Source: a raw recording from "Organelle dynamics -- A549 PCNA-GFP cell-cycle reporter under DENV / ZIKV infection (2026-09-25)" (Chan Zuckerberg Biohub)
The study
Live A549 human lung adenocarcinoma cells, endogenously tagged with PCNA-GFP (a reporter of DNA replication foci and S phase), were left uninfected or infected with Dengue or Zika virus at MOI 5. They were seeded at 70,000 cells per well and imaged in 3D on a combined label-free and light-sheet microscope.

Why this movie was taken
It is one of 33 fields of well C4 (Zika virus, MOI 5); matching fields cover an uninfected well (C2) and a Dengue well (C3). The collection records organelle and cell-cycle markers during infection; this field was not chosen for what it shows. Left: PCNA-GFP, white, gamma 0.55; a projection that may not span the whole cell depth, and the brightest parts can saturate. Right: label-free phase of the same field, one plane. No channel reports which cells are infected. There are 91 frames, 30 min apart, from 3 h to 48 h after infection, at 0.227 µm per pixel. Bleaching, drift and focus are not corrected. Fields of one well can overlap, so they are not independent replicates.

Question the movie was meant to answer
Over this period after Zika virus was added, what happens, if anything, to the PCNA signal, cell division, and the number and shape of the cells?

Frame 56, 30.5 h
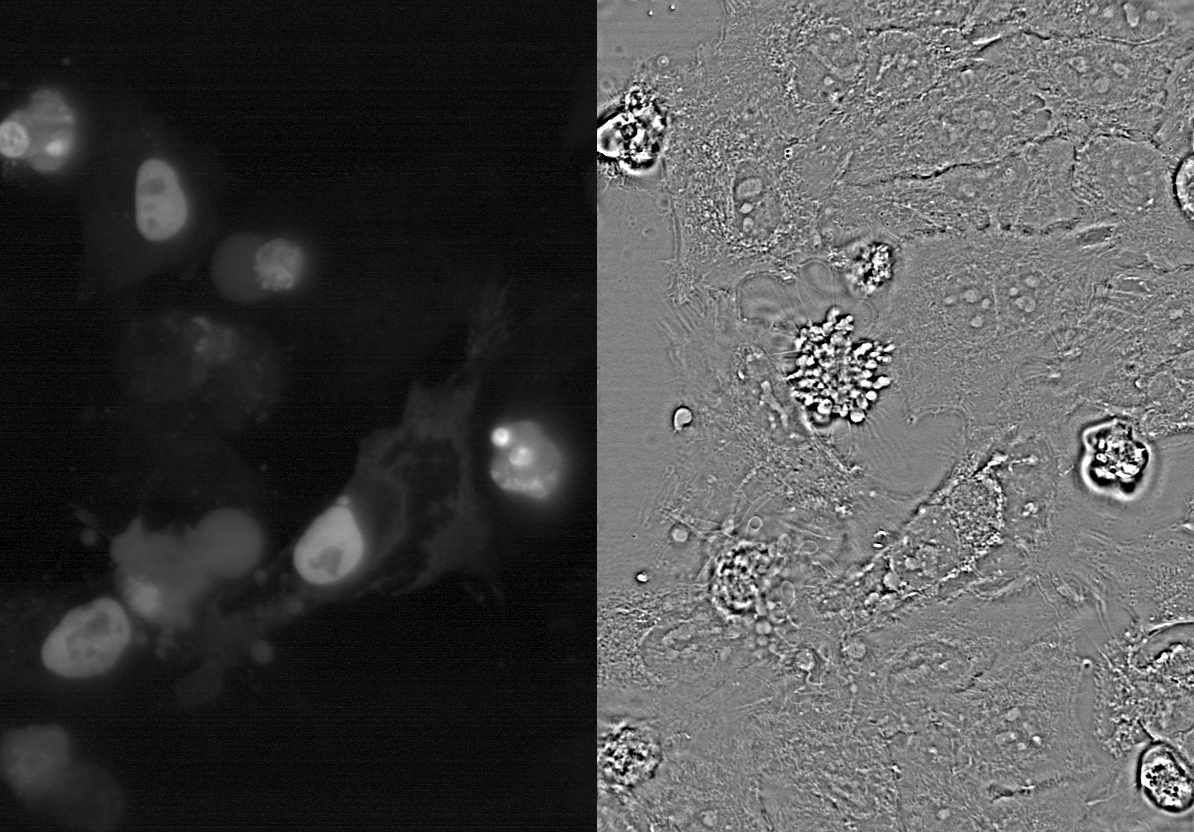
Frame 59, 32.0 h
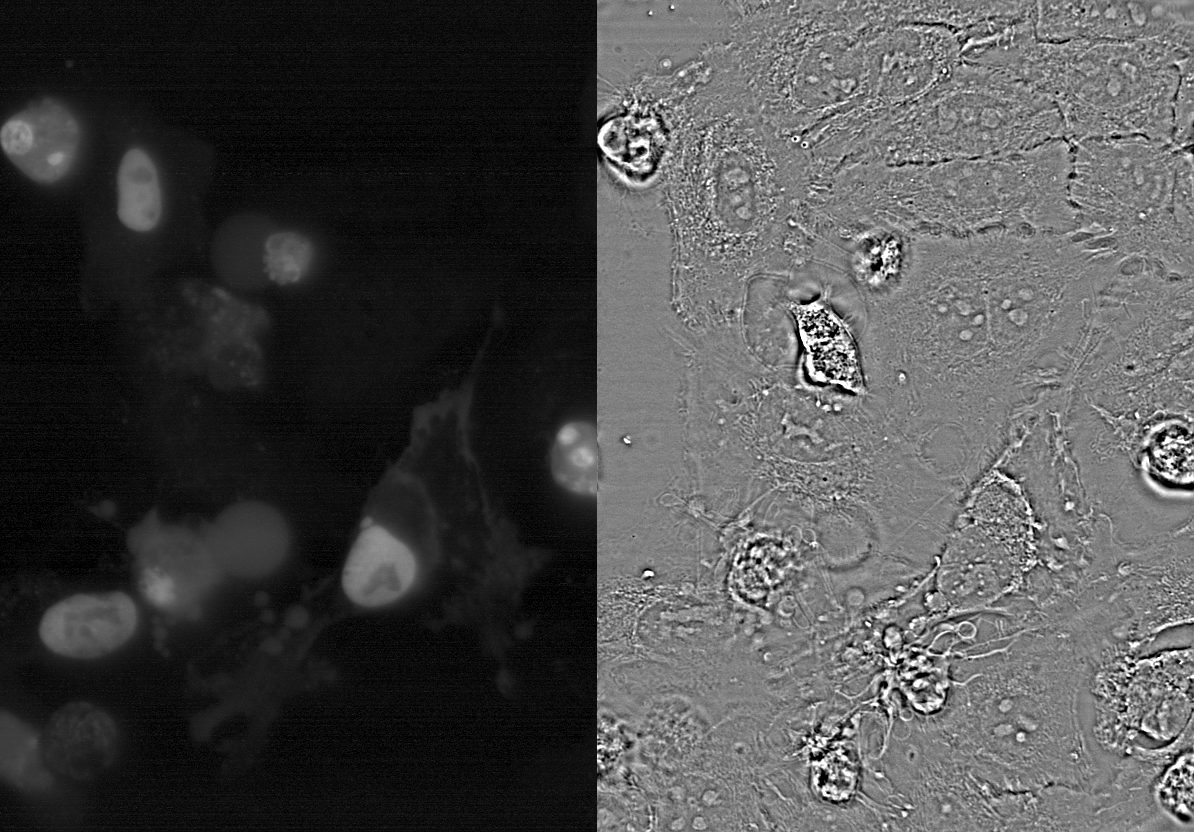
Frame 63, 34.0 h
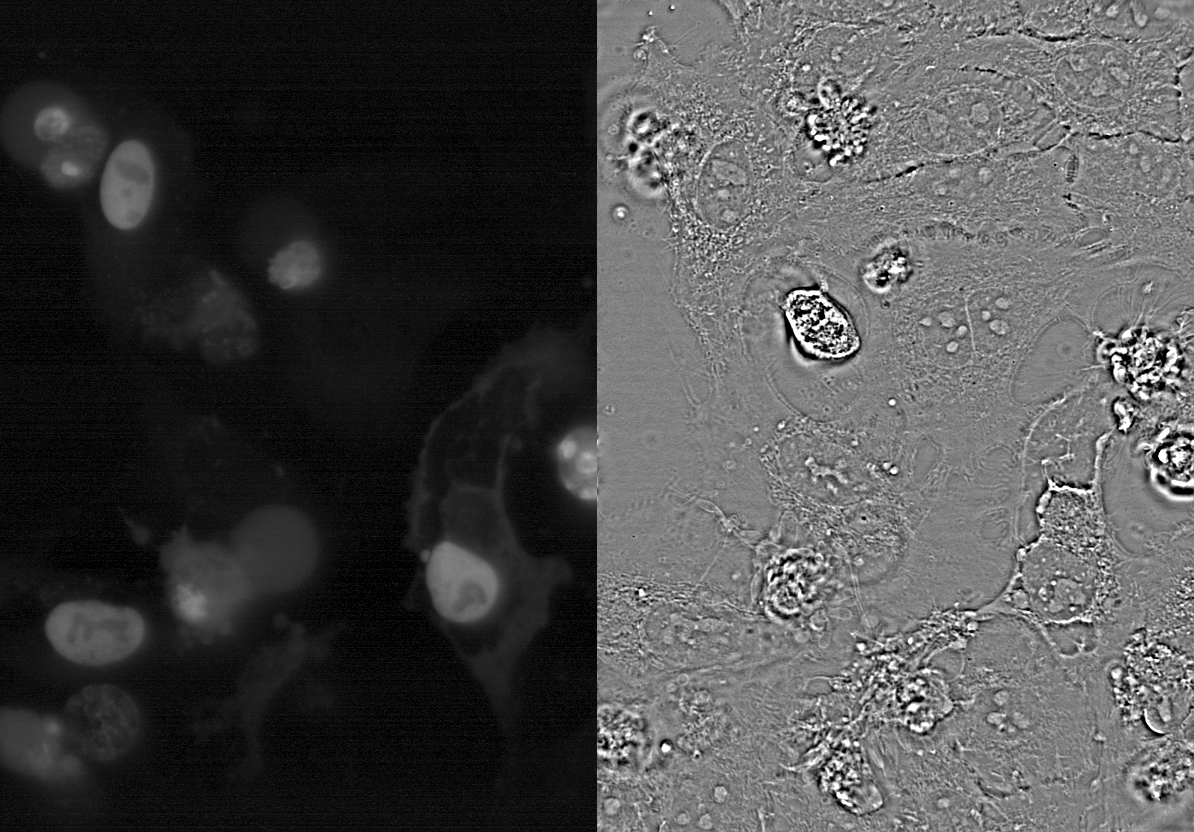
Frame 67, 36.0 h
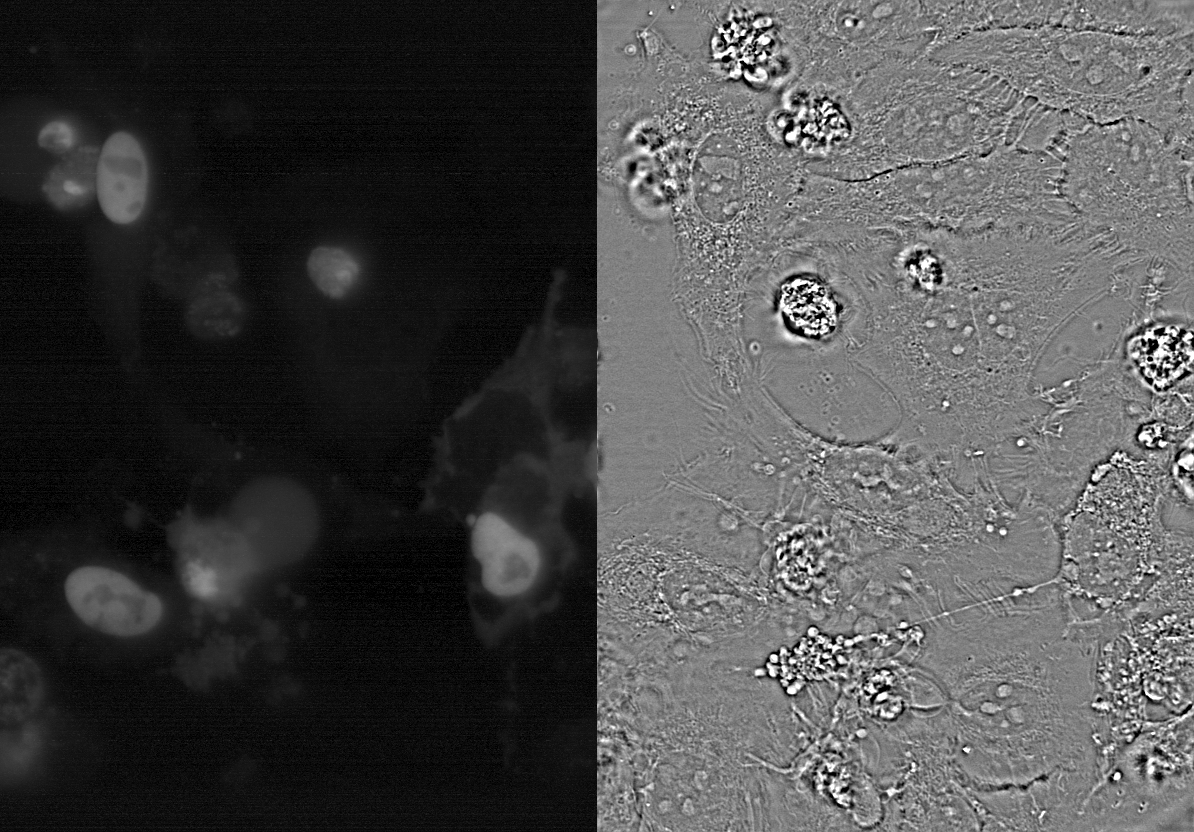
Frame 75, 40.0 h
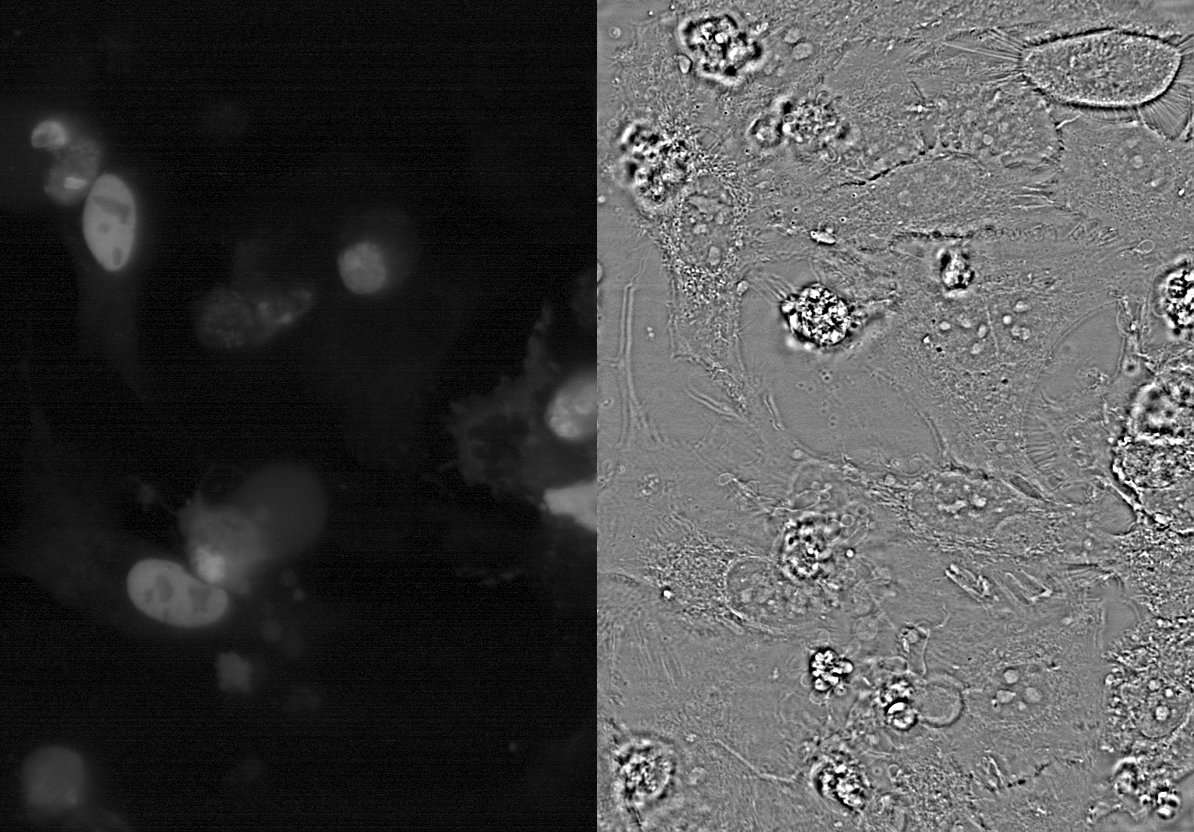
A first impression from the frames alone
A living cell may sever its rear cytoplasm, which then blebs and condenses without a nucleus. Seen in frames: at 32-33.5 h a PCNA-bearing rear lamella is joined to the migrating daughter by a narrowing neck; by 34-35 h the PCNA patch is isolated, with only a thin straight tether in phase. At 36 h grape-like vesicles fill this area, and by 37.5 h a small compact PCNA-positive body lies there, still visible at 39-41.5 h. The parent stays spread until about 43 h. The notes call this material debris. Inference: it may be the cell's own abandoned tail, an anucleate fragment running an apoptosis-like contraction about 7 h before its parent collapses. Cell fragments can run apoptotic programmes without a nucleus, as known from enucleated cytoplasts. Overlap with a dying GFP-poor cell or scraps of the earlier corpse could look alike.

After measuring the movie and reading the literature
Shed piece of living cell blebs and contracts
In one event in one Zika-treated culture, a lung cancer cell drew out its rear until a piece with no visible nucleus was left isolated; the piece blebbed and shrank to a small ball within about an hour, while its parent stayed spread for about seven more hours, and why it contracted is untested.

This is one event, in 1 of 6 movies viewed. The tests that would name its cause (DNA dye, caspase, annexin, membrane dye, z-planes, an infection marker) cannot be run on these data, so the shape change is shown and its cause is not.

After an older neighbour died at 28.5 h, a surviving daughter spread a PCNA-bearing lamella into the vacated space. As she moved right, her rear was drawn into a neck. GFP along it was clearly above background at 31.0-32.0 h, ambiguous at 32.5-33.0 h, clear at 33.5 h and absent from 34.0 h. The isolated patch covered 263-300 um2 and had no PCNA-bright nucleus: peak over mean about 1.5, against about 11-fold nuclear enrichment in the parent. At 36.0 h it turned grape-like; at 36.5 h it was a round body of 75 um2, shrinking to 43 um2 by 38.0 h.

Two measurements tie body to patch. Its GFP total matches the patch's to about 25-30% under four background choices, with an unexplained dip at 36.5 h and a slow later decline. The GFP-poor corpses beside it, the main rival, hold 5-10k units against 65-86k.

Against the first reader's account: a tether persisted in phase to 36.0 h and was lost by 36.5 h, with up to about 1 unit of GFP along it. Final severance and blebbing therefore share one interval, and full independence of the piece is not proven. Severing-induced contraction is as likely as an apoptotic programme: the nearest paper I opened shows anucleate pieces of cut cells blebbing without any need for apoptosis. A compact, GFP-retaining body lasting hours argues against simple lysis but does not decide. The parent stayed spread through 43.0 h and had retracted at 43.5 h, partly outside the frame.

An uninfected field held a patch without a PCNA-bright nucleus that stayed spread for about 18 h. It hints that such pieces need not involve virus or contract quickly, but the rounded body nearby did not carry its GFP, so it is neither a repeat nor a clean control.

A projection could overlay objects, and might cause the dip; single-plane phase independently shows the blebbing and rounding. No averaging was involved.

The record has no paper. Shed nuclei-free fragments, blebbing anucleate fragments and vesiculating apoptotic footprints are known. What is left is one unforced separation followed by condensation of the whole piece while the parent stayed spread: a documented single case of a known kind.

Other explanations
1. A separate GFP-poor nucleated cell dying there (about 5%). For: two GFP-poor cells round up beside the patch at 31.5 h. Against: both corpses stay visible separately and hold 5-10k GFP against 65-86k; no PCNA-bright nucleus. A small unlabelled nucleus cannot be excluded without DNA stain.
2. Debris or 'footprint' of the GFP corpse of 28.5 h (about 5%). For: its round blebs are close and the patch occupies ground it vacated. Against: the patch is continuous with the daughter at 31.0-32.0 and 33.5 h, moves like a lamella and condenses as one body.
3. Contraction triggered by severing or de-adhesion rather than an apoptotic programme (about 45%). For: beaded tether and blebbing in the same frame; cut anucleate fragments bleb (PMC4552846). Against: GFP separation came about 2 h earlier and the body stays compact for hours.
4. Still joined by a thin tube until 36 h (about 25%, compatible with the main account but weakens 'autonomous'). For: phase tether, up to about 1 unit of line GFP. Against: a steep fall from 15.8 at 33.5 h.
5. Imaging or projection artefact (about 2%). A projection could overlay separate objects or miss parts out of depth, and may explain the 36.5 h dip; but single-plane phase shows the same blebbing and rounding, and the neck and body are followed in consecutive frames. No frame averaging was used.

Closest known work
Nearest opened: PMC4552846, Dictyostelium and human leukocytes cut with a microneedle; the anucleate part blebs vigorously while the nucleate part migrates on. Differs: surgical cut, blebbing soon after; the passages read describe no lasting condensation.
PMC12528690 (opened): 'footprint of death', adherent membrane left by retracting apoptotic cells that rounds into about 2 um vesicles, also after influenza A infection. Differs: parent already apoptotic; many small vesicles, not one 8 um body.
PMC12376581 (opened): tumour cells shed nuclei-free fragments in capillary bifurcations and mostly stay viable. Differs: shear-driven; fragment contraction not described in the passages read.
PMC12341899 (opened): enucleated amoebae keep migrating.
PMC4490561 (abstract only, not opened): beaded protrusions of apoptotic monocytes give nucleus-free apoptotic bodies.
PMC7349056 (abstract only): Zika-induced death of A549 cells, context.
From memory, untested: 1994 reports of apoptosis in enucleated cytoplasts; one guessed id was unavailable.
Left as new: one unforced separation of a cytoplasmic piece that then condensed as a whole while its parent stayed spread.

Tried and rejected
Automatic thresholding leaked into the corpse halo (frames 58, 62-67, 77); those values were dropped for hand-drawn regions, whose totals were then tested with 4 backgrounds and with the second corpse excluded: conservation holds to about 25-30% only. Uninfected C2 0347 looked like a replicate because a granular mass blebbed nearby when the patch vanished; the rounded body shows a median GFP excess of about 2-7 against about 143 expected if GFP were conserved, while the same test on the main body gives 57.5 against 7.3. Not counted. A round GFP object in Dequeue field Dengue 0158 (frames 86-91) looked mitotic; a dim spindle in Zika 0353 could not be told from a GFP-poor cell. Searches (titles and abstracts) found no paper on self-severed fragments contracting like apoptotic cells; this is weak evidence of absence.

